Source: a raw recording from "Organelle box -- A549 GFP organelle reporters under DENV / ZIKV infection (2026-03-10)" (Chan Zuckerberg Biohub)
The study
Live A549 human lung adenocarcinoma cells, each well carrying one GFP-tagged organelle marker, were imaged in 3D every 6 h on a spinning-disk confocal in four conditions: two uninfected wells, one Dengue-infected and one Zika-infected.

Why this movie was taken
It is one of many fields collected in a survey of organelle markers, and nobody chose it for what it shows; it may be uneventful. This field is from uninfected control well A1, so no virus was added. Left panel: GFP-tagged NPM1, a nucleolus marker, as the archive's maximum projection, which may not span the cells' whole depth; reduced in size, gamma 0.7, fixed contrast, and the brightest parts can saturate. Right panel: label-free phase of the same field, a single plane reconstructed from brightfield. Scale 0.353 µm per pixel. There are only 4 frames, at 0, 6, 12 and 18 h after the first, so cells can move, divide or detach unseen between them. Bleaching, drift and focus are not corrected. Fields of one well may overlap and are not independent replicates.

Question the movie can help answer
Without virus, what do the NPM1-GFP signal and the cells' number, shape and arrangement look like over 18 h, as a baseline for the infected wells?

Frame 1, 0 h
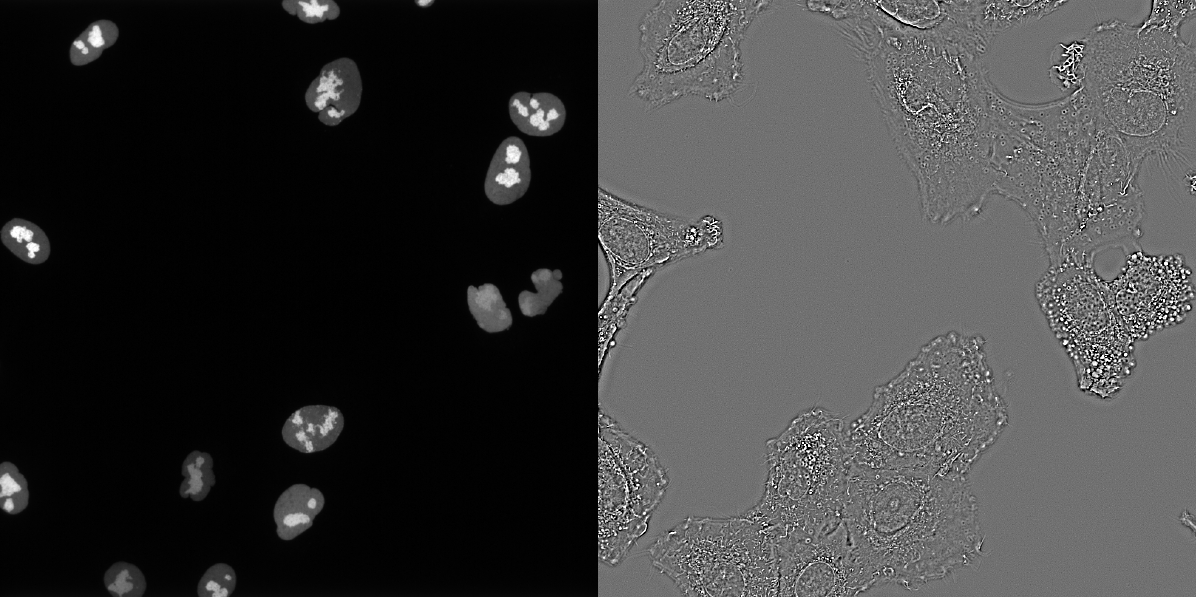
These A549 lung adenocarcinoma cells carry GFP-tagged NPM1, a protein that shuttles between the nucleoplasm and the granular component of the nucleolus, where ribosomal subunits are assembled. In other work, NPM1 pentamers bind rRNA and arginine-rich proteins to form a liquid-like condensate (PMC4786410), so how strongly it concentrates there depends on continuing rRNA synthesis and falls with nucleolar stress or mitosis. With no virus added, this field asks how much nucleoli, cell number and cell arrangement vary on their own over 18 h.

About 15 nuclei are at least partly in view, and most cells look to be in interphase. NPM1 fills one to several lobed, irregular nucleoli per nucleus above a weaker nucleoplasmic pool, consistent with active ribosome production. The cells are spread flat in loose islands with nearly half the substrate bare, leaving room to migrate or divide.

Two neighbouring cells differ: NPM1 is spread almost evenly through misshapen, indented nuclei, one with a small bleb, and their cytoplasm is coarsely granular with beaded edges. They are probably stressed or dying; recent sister cells rebuilding nucleoli are possible, but the granularity argues against it, and one nucleus holds about 1.6 times the NPM1 signal of the other. A granular cell in the lower island has a small, lobed nucleus with dim NPM1, but its nucleoli stand out as well as its neighbours' do, so it probably just expresses less of the tagged protein. So even the baseline includes abnormal nucleoli.

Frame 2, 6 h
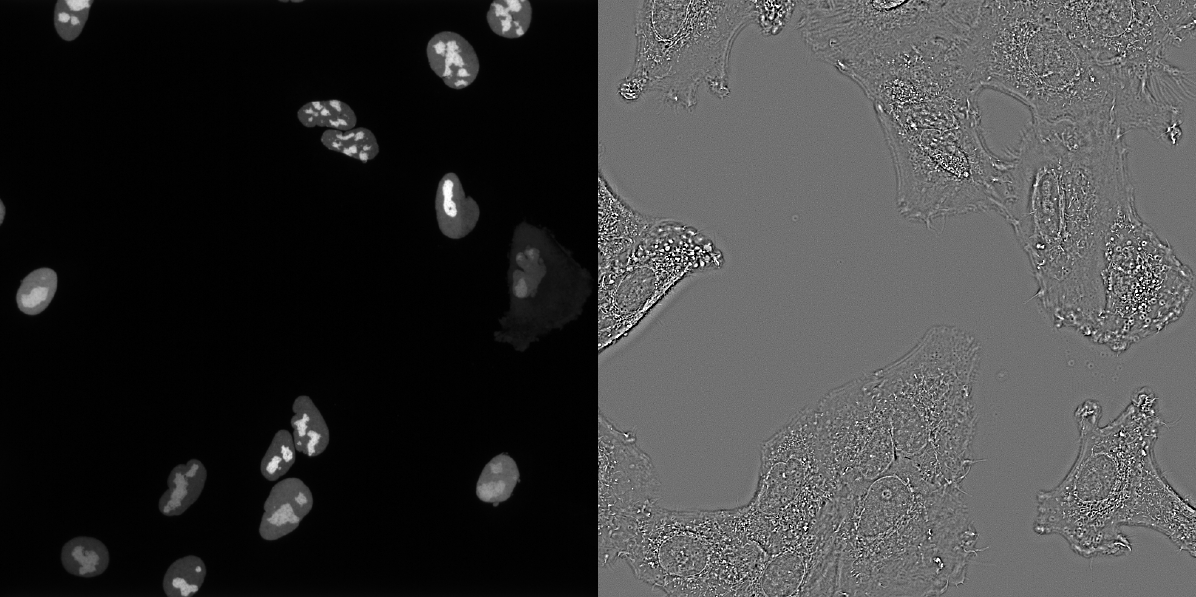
Over these 6 h the island cells probably divided twice while one abnormal cell let NPM1 out of its nucleus. Where a single large nucleus sat in the upper island, two smaller, touching nuclei now share a similar scatter of about six small nucleoli each, as expected when daughters rebuild nucleoli around several rDNA sites in early G1. Each holds about half the single nucleus's area and NPM1 signal, which strongly supports division. A second close pair in the lower island has fewer, larger nucleoli and unequal nuclei. Mitosis fell between frames, so for that pair neighbours moving together remains possible.

Of the two abnormal cells, the one with the deeply indented, blebbed nucleus remains in place. Its nuclear NPM1 has dimmed and a faint signal now fills its cytoplasm, while the whole cell's signal is little changed, so NPM1 has moved rather than been lost, probably because its nuclear envelope leaks. The nucleus is still sharply outlined in a spread, granular cell, which argues against mitosis. Its partner either detached or moved; a cell now lying below, touching another at the field's edge, has the same nuclear area, NPM1 signal and low nucleolar contrast. It is probably that partner, now smoother, though an arrival is possible.

At the tip of the left island, a nucleus with weak nucleolar contrast lies near where one with sharp nucleoli was. Either cells exchanged places or that cell's NPM1 redistributed.

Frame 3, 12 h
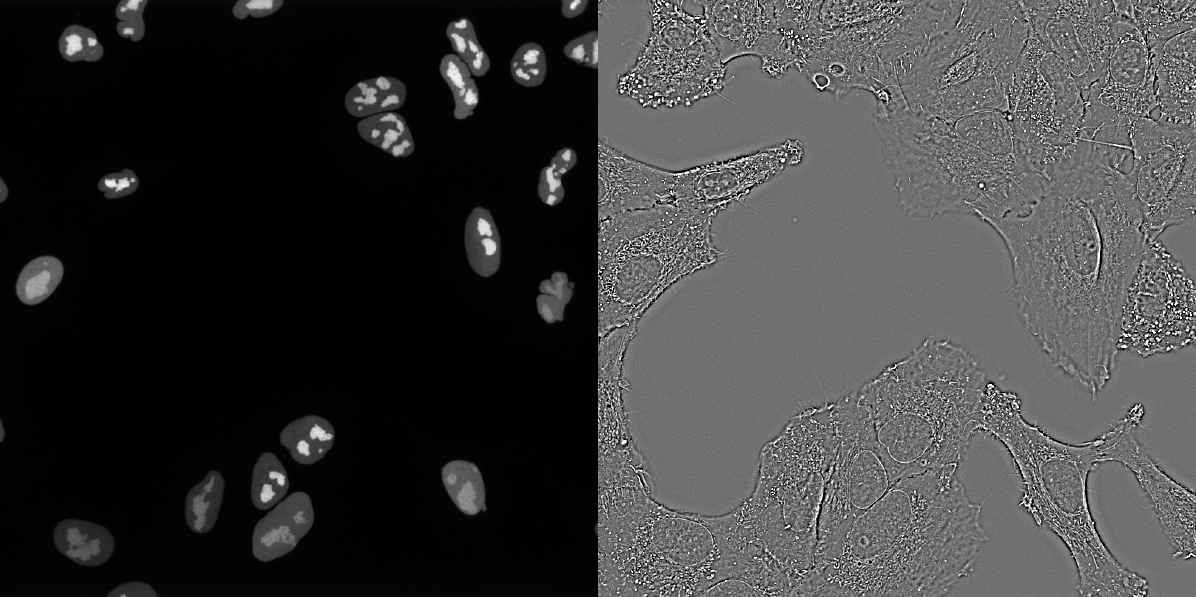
The abnormal cell has recovered its compartments rather than died. NPM1 has largely cleared from its cytoplasm and is again confined to a deeply lobed nucleus, with about the same signal the nucleus held at 0 h. Its envelope therefore probably ruptured and resealed, letting NPM1 be reimported; in other cancer cells such ruptures are repaired within minutes to about an hour (PMC8750110). Exit from a failed mitosis could also restore the signal, but this nucleus was already lobed before the leak and kept its outline during it. Poor nucleolar contrast and granular cytoplasm show the cell is still not normal.

The touching pair in the upper island now has nuclei about 30% larger, with three or four broader nucleoli each instead of about six. That is how daughters would look as they grow through G1 and their liquid-like nucleoli fuse, which strengthens the case for division.

Nuclei at least partly in view rise from about 16 to about 24, mostly around the upper island and edges. That is too many for division alone at a typical A549 doubling time of about a day (PMC7781920), so cells probably also migrated in. Cells extend into bare substrate, and the low-contrast cell that stood apart from the islands now reaches the lower one while still touching its neighbour at the field's edge. It survives with its weak nucleoli, so low contrast alone does not signal imminent death here.

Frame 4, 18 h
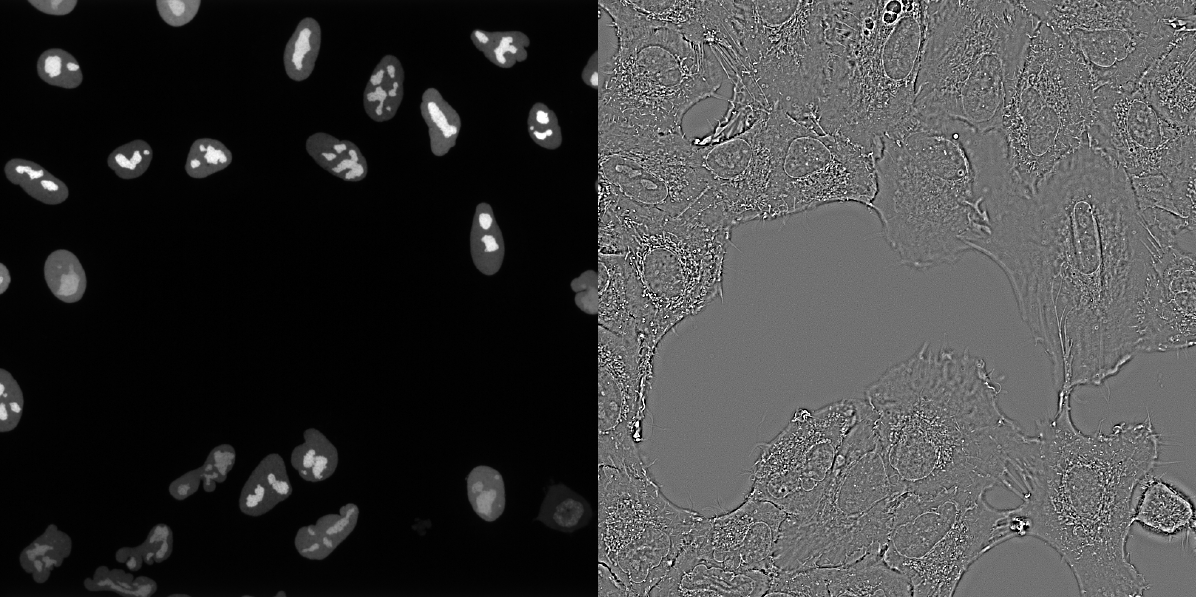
The islands are merging as cells migrate and multiply, while nuclear shape becomes more variable. Cells now bridge the upper and left islands, a long cell from the upper island touches the lower one, and nuclei at least partly in view rise from about 24 to 27. Bare substrate shrinks from a little under a third of the field to about a fifth.

A compact cell beside the low-contrast cell, where its spread neighbour lay at 12 h, has dim NPM1 throughout and a brighter, clumpy ring about 10 µm across with a dark centre but no nucleolus. It is probably that neighbour retracting for mitosis: nucleoli disassemble and NPM1 joins the layer coating the chromosomes (PMC4032110), which could look like this as they gather in a ring. Injury with a leaky nucleus is the alternative. A tiny NPM1-bearing fragment at the lower island's edge may be shed from a dying cell.

Several lower-island nuclei are now lobed, one into a dumbbell, where most were smooth ovals at 12 h. They keep NPM1 inside and retain nucleoli, so they are not obviously dying, and the dumbbell holds about as much NPM1 as before, so it has not divided. Squeezing between neighbours or faulty mitotic exit could explain them. The presumed daughters have moved apart but still hold three to five nucleoli each, so fusion has not advanced since 12 h. The low-contrast cell has spread and joined the lower island, still with weak nucleoli.

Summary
NPM1 concentrates in nucleoli, where ribosomes are assembled, so its distribution reports nucleolar organisation and nuclear integrity. At 0 h most of these uninfected A549 cells held bright, lobed nucleoli in smooth nuclei, while two granular neighbours had misshapen nuclei with almost even NPM1. By 6 h close nuclear pairs suggested two unseen divisions; in the upper pair each nucleus held half the earlier nucleus's area and NPM1. One abnormal cell had NPM1 in its cytoplasm at 6 h, and by 12 h its lobed nucleus had regained it. I read this as envelope rupture and repair. A failed mitosis is less likely, because the nucleus was already lobed at 0 h. The upper pair's nuclei enlarged as their nucleoli became fewer and broader, as expected in G1. Nuclei in view rose from about 15 at 0 h and 16 at 6 h to 24 at 12 h and 27 at 18 h, probably through migration as well as division, and bare substrate shrank from nearly half the field to about a fifth. At 18 h several lower-island nuclei were lobed and one compact cell was probably mitotic.

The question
The movie answers this partly. All four frames show the baseline: NPM1 stays mainly nuclear and, in most cells, forms one to several distinct nucleoli, while cells spread flat and fill bare substrate. The number of nuclei in view nearly doubles, mostly between 6 and 12 h, but cells crossing the field edge prevent a growth rate. The baseline also includes weak nucleolar contrast (0–18 h), cytoplasmic NPM1 (6 and 18 h) and lobed nuclei (clearest at 18 h), so none of these alone would indicate infection. Two fields of the other uninfected well show all three as well. One field cannot give their frequencies, and bleaching, focus and saturation limit intensity comparisons. The 6 h gaps leave division, death and cell identity uncertain.

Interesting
1. A lobed nucleus lost part of its NPM1 to the cytoplasm and regained it (0–12 h), while the cell's signal stayed within about 12% of its starting value. Rupture and repair fits best; mitotic slippage is not excluded. I am fairly sure it is one cell, but less sure of the cause. Imaging every 5–10 min with an NLS reporter and labelled histone would separate them.

2. A cell at the left edge and one that joined the lower island appear to keep weak nucleolar contrast from 6 to 18 h while staying spread. They may make less rRNA, or express more NPM1-GFP than their nucleoli can hold, although their signal lies within the range of cells with sharp nucleoli, which counts against the second. Similar cells occur in the other uninfected fields checked. The persistence is fairly clear, the cause is not. EU labelling of nascent rRNA with total NPM1 staining, cell by cell, would test both.

3. Lobed nuclei cluster in the lower island at 18 h. Crowding, faulty mitosis or accumulated imaging stress could explain this. A sparser field of the same well had almost none throughout, which fits crowding, whereas the other uninfected well already had some at 0 h, which weakens imaging stress as the sole cause. The shapes are clear, but their link to one another is a guess. Comparing lamin staining, DNA content and local density in imaged and unimaged wells would help.

